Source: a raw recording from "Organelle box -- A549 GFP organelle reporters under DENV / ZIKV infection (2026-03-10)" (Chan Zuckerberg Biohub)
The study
Live human lung adenocarcinoma cells (A549), each well carrying one GFP-tagged organelle marker, were imaged in 3D every 6 hours in two uninfected wells, one Dengue-virus well and one Zika-virus well. The collection allows organelle reporters to be compared over time with and without infection. With this marker there are 29 uninfected, 16 Dengue and 16 Zika fields.

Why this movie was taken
It is one uninfected control field, from well A5, and was not selected for any event. Left: GFP-tagged G3BP1, listed as a stress granule marker, as a maximum projection that may not span the whole cell depth. Right: label-free phase of the same field, one plane, reconstructed from brightfield. Scale 0.353 µm per pixel. There are only 4 frames, at 0, 6, 12 and 18 h after the first; filming began a few hours after virus was added to the infected wells. Cells can move, divide or detach unseen between frames. GFP is shown with gamma 0.7 and fixed contrast, and the brightest parts can saturate. Bleaching, drift and focus are not corrected. Fields of one well may overlap.

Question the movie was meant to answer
Without added virus, how is G3BP1-GFP distributed in the cells, and do its distribution, the cells' shape or their number change over 18 h?

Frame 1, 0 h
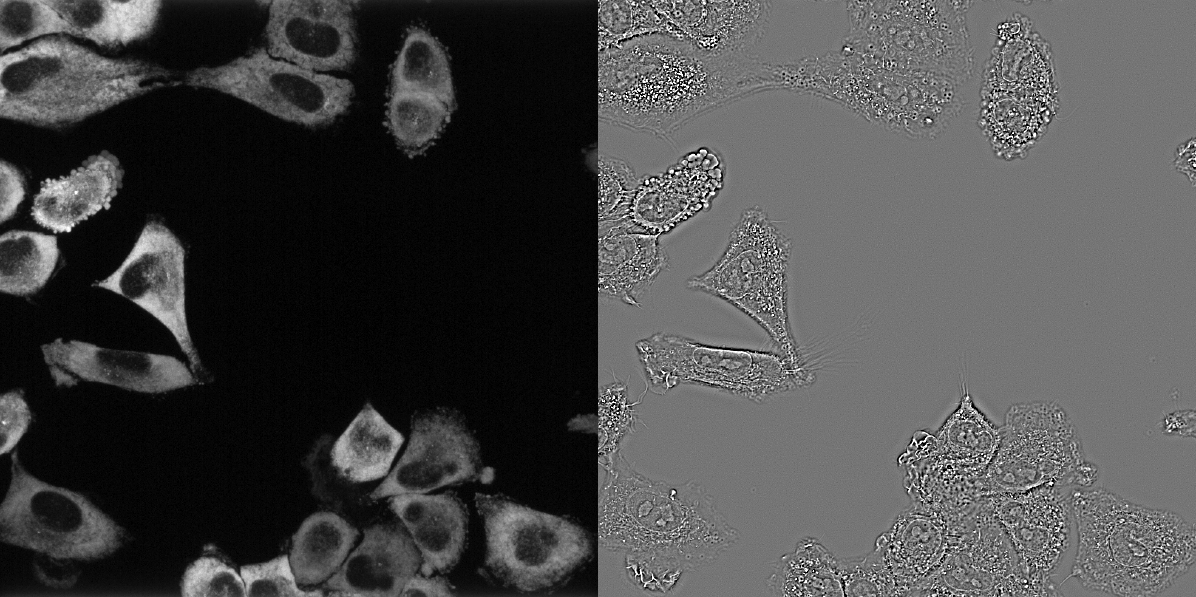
G3BP1 is an RNA-binding protein that helps decide whether stalled messages condense. In unstressed cells it is mostly dispersed in the cytoplasm. When translation initiation stalls and untranslated mRNA builds up, known work shows G3BP1 condensing with it into stress granules (PMC10830107). Flaviviruses can interfere with this response (PMC6613768), so this uninfected field gives the baseline against which Dengue and Zika wells can be read.

At this first time point most A549 cells look unstressed by this measure. G3BP1-GFP fills the cytoplasm smoothly and is largely excluded from the nuclei, with no large cytoplasmic granules. Most nuclear voids are ovals, but several in the lower cluster are notched or split in two. Faint specks lie near the nucleus in a number of cells, including the spindle-shaped cell and both halves of the paired body; they are too small and sparse to suggest a stress response. Brightness differs between neighbours, probably from unequal reporter expression and cell thickness.

The cells are subconfluent, some clustered and others spread or elongated, with thin fibres trailing where two tips meet, probably retraction fibres left as an edge withdrew. One compact cell is covered in blebs that contain G3BP1-GFP, so cytoplasm has pushed into them. Its nuclear outline is still intact in phase. It could be dying or respreading after division; a single frame cannot decide. The paired, rough-edged body has two nuclei and a cleft starting between them, so it is probably two cells, perhaps recently divided daughters.

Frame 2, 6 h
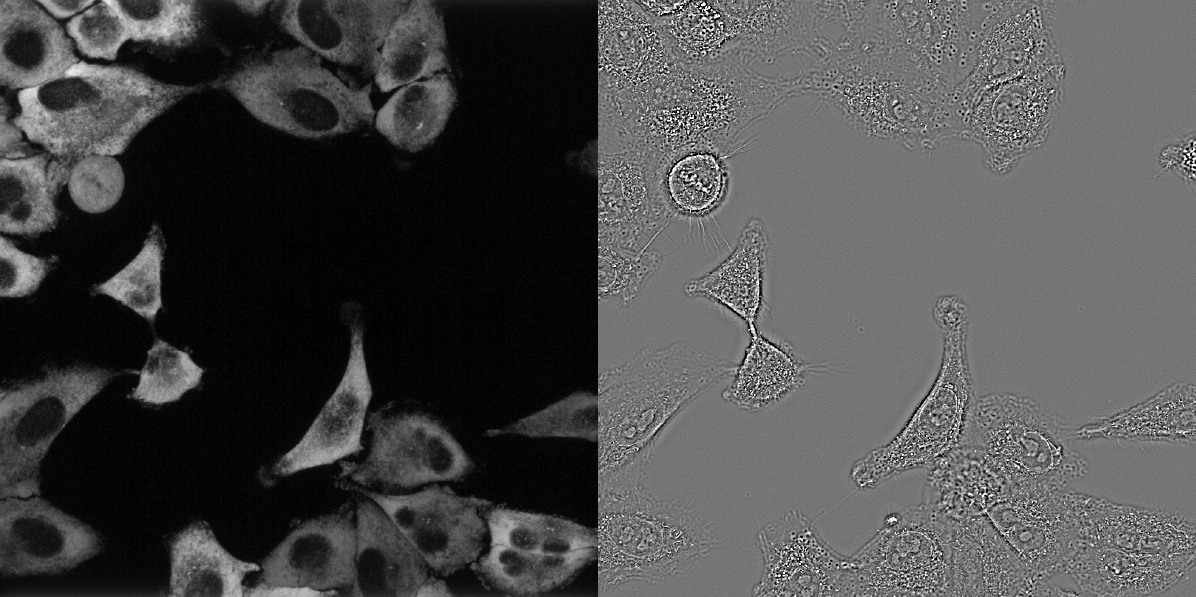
The uninfected population is dividing and spreading, while G3BP1-GFP stays dispersed. The clearest completed division is at the end of the lower cluster: the single large cell there has been replaced by two cells side by side within nearly the same outline, at the same average G3BP1 brightness. A straight boundary separates them, and their nuclei mirror each other across it, each split into two G3BP1-free parts. They are almost certainly sisters in early interphase.

Beside the left-hand cluster, one cell has rounded into mitosis, anchored by radiating retraction fibres. Its chromosomes form a bar in phase, probably a metaphase plate seen edge-on. With the nuclear envelope dismantled, G3BP1 fills the whole sphere except a faint central slit where chromosomes probably exclude it. It stands about 8 µm from where the blebbed cell was and may be that cell, which would argue that the blebbing was not death, but a neighbour is possible.

Below it, two small cells joined by a thin bridge are probably daughters of the triangular cell late in cytokinesis. They match closely in G3BP1 brightness; the upper one keeps the triangular cell's corner but only about half its area and signal. The triangular and spindle-shaped cells already touched here, so contact between neighbours is not excluded. The rough-edged pair has become two smoother, spread cells with a clear boundary.

Near the lower cluster, a cell has become strongly elongated, consistent with migration. A few tiny G3BP1 specks persist beside nuclei, but no cell shows the large, numerous granules expected of a strong stress response.

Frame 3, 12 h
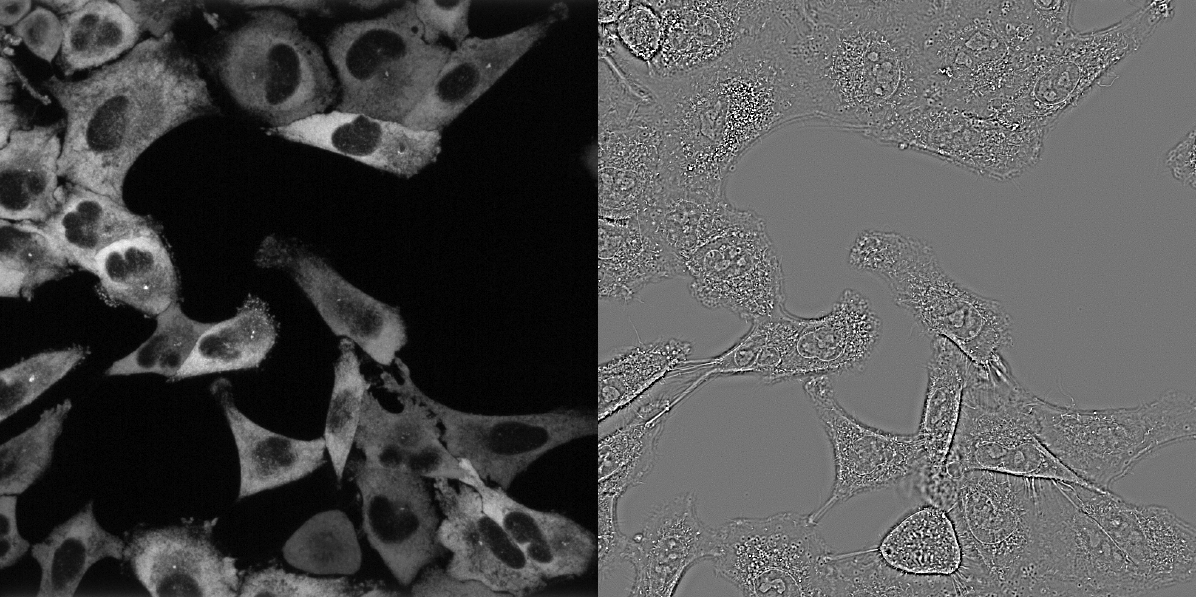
The mitotic cell beside the left-hand cluster has left its rounded state. Two adjoining, spread cells near that place have lobed nuclei that exclude G3BP1 and could be its daughters with nuclear envelopes rebuilt. The earlier bridged pair could equally have moved here, because 6 h gaps break lineage tracking. The two cells just below differ clearly in G3BP1 brightness, which makes them less likely to be sisters.

The sisters at the end of the lower cluster are still side by side. Their nuclei, each split in two at 6 h, are now larger and more continuous, one a smooth ellipse and the other still notched. This fits nuclei expanding and rounding out after mitosis.

Near the bottom, another cell has thickened and pulled in its edges, leaving retraction fibres. G3BP1 fills it with only a faint, dimmer centre instead of a sharp nuclear void. That suggests mitosis, but no chromosome bar is clear in phase, so a thick contracted cell is possible. Cells now occupy more of the central gap, through spreading, migration and probably division. The upper cluster's smooth concave edge suggests actomyosin tension between adhesion sites.

One or a few compact G3BP1 spots are now clearer in several cells. They may be small condensates, but most G3BP1 remains dispersed, arguing against widespread stress-granule assembly. Fine dots along ragged margins are probably cytoplasm in small protrusions or retraction remnants.

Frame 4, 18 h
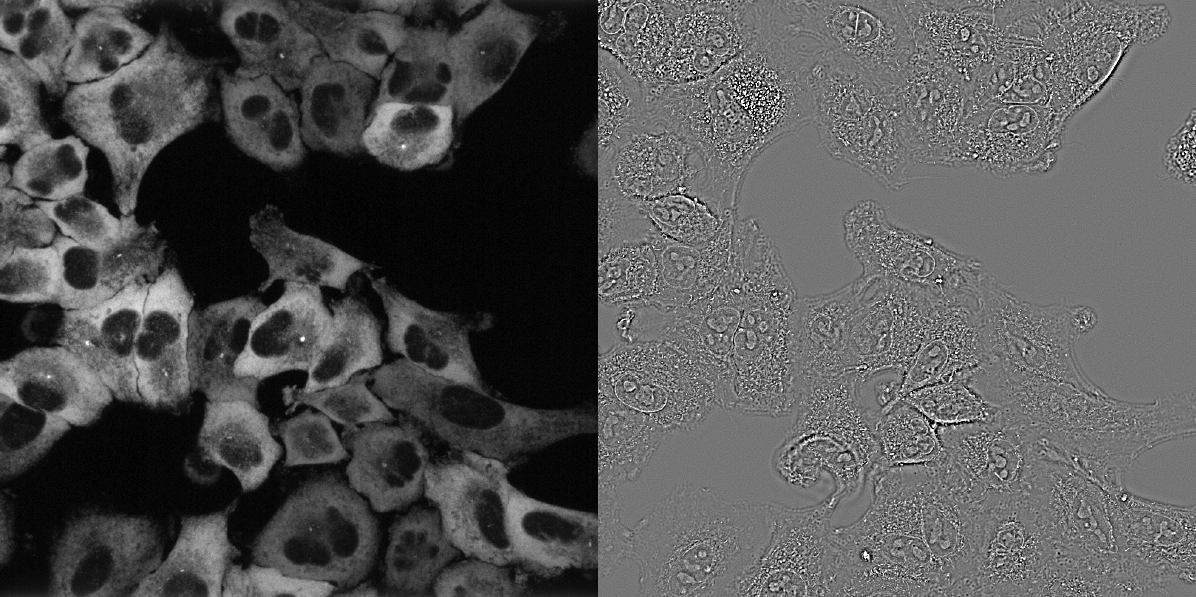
The uninfected population is still filling open space, and G3BP1-GFP remains mostly dispersed. Cells now cover about half the field, against about two fifths at 12 h, probably through division, spreading and migration together. The unequally bright pair seems to have moved toward the centre together, now linking the left cluster to the lower group. Beside it, two bright cells lie flat against each other along a narrow straight boundary with their nuclei facing. They may be the lobed-nucleus neighbours of 12 h moved some 30 µm, or new daughters of one of them. Above them, the large cell has drawn its cytoplasm into a taper touching the cluster, suggesting contractile tension on an anchored point.

The thickened lower cell is no longer recognisable. A large, flat cell with two nuclear voids, similarly dim in G3BP1, now lies where it stood. It could be the same cell respread with two nuclei after incomplete division, or a neighbour that moved in. Compact cells some 40-50 µm away are less direct candidates for its daughters.

Lobed or split nuclei are now widespread, though the sisters at the end of the lower cluster have elongated, mostly smooth nuclei and have begun to move apart. In them, at least, the split shape was temporary.

Several cells carry one or two compact G3BP1 spots beside the nucleus, perhaps small condensates or reporter aggregates. They remain few while the surrounding cytoplasm stays filled, so across these four time points growth and crowding brought no widespread stress-granule response.

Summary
G3BP1 is an RNA-binding protein that, in known work, condenses with untranslated mRNA into stress granules when translation initiation stalls. In these uninfected A549 cells it stayed mostly dispersed through the cytoplasm and largely outside interphase nuclei, so the cells showed no sign of a strong stress response.

At 0 h the culture was subconfluent, with one blebbing cell and a rough-edged pair. By 6 h a large cell at the end of the lower cluster had been replaced by two mirror-image cells, the clearest division here. Another cell had rounded up at metaphase, with G3BP1 filling all but a faint central slit, and two small cells joined by a bridge were probably daughters of the triangular cell finishing cytokinesis. At 12 h a lower cell had thickened, perhaps for another division, while elongated cells moved into open space. By 18 h cells had linked the left and lower groups, and more occupied the field. Faint specks beside nuclei were present from 0 h; at 12 and 18 h some cells carried one or two clearer compact spots without visible depletion of the surrounding pool.

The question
Largely answered for this field. G3BP1-GFP was diffuse and cytoplasmic in all four frames; the main visible change was that a few compact spots became clearer, with no widespread granules. The reporter can form granules: with the same display, some cells in one Zika and one Dengue field from this experiment gained many bright G3BP1 granules from 6 h, far more than here or in three other uninfected fields. Shapes varied throughout: cells rounded, elongated, spread and packed together. Visible cells, including those cut by the edge, rose from roughly 25 at 0 h to about 40 at 18 h, and the area they covered doubled from about 26% to 52% of the field. Division contributed, but migration into the field cannot be separated from it. Six-hour gaps could hide brief granule assembly, mitoses and deaths.

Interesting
1. Lobed or split, G3BP1-free nuclear areas occur in roughly a quarter of readable cells at 0 h and in close to half at 18 h by eye. They are also common at every time in other uninfected fields, so they are not peculiar to this one. In one sister pair split nuclei became mostly smooth over 12 h, suggesting that some are young post-mitotic nuclei; multinucleation, faulty mitosis or light damage could explain others. I am moderately sure of the increase and unsure of its cause; projection or focus could exaggerate it. Test with DNA and lamin labels, 10-minute imaging and wells imaged only once.

2. The lone compact spots often lie near the nucleus, and in the upper pair such specks were seen at both 0 and 6 h. They could be small stress granules, contacts with P-bodies, centrosome-associated protein or reporter aggregates. Their presence is fairly certain, their identity unknown. Test by co-staining poly(A) RNA, endogenous G3BP1, DCP1A and pericentrin, and by adding cycloheximide, which should dissolve classical stress granules.

3. Neighbours differ strongly in G3BP1 brightness, yet bright cells stay largely diffuse. In other work, high G3BP1 expression can trigger granules, so these cells may remain below that threshold. Confidence is moderate, because thickness and saturation affect brightness. Test by calibrating GFP concentration per cell and titrating arsenite.

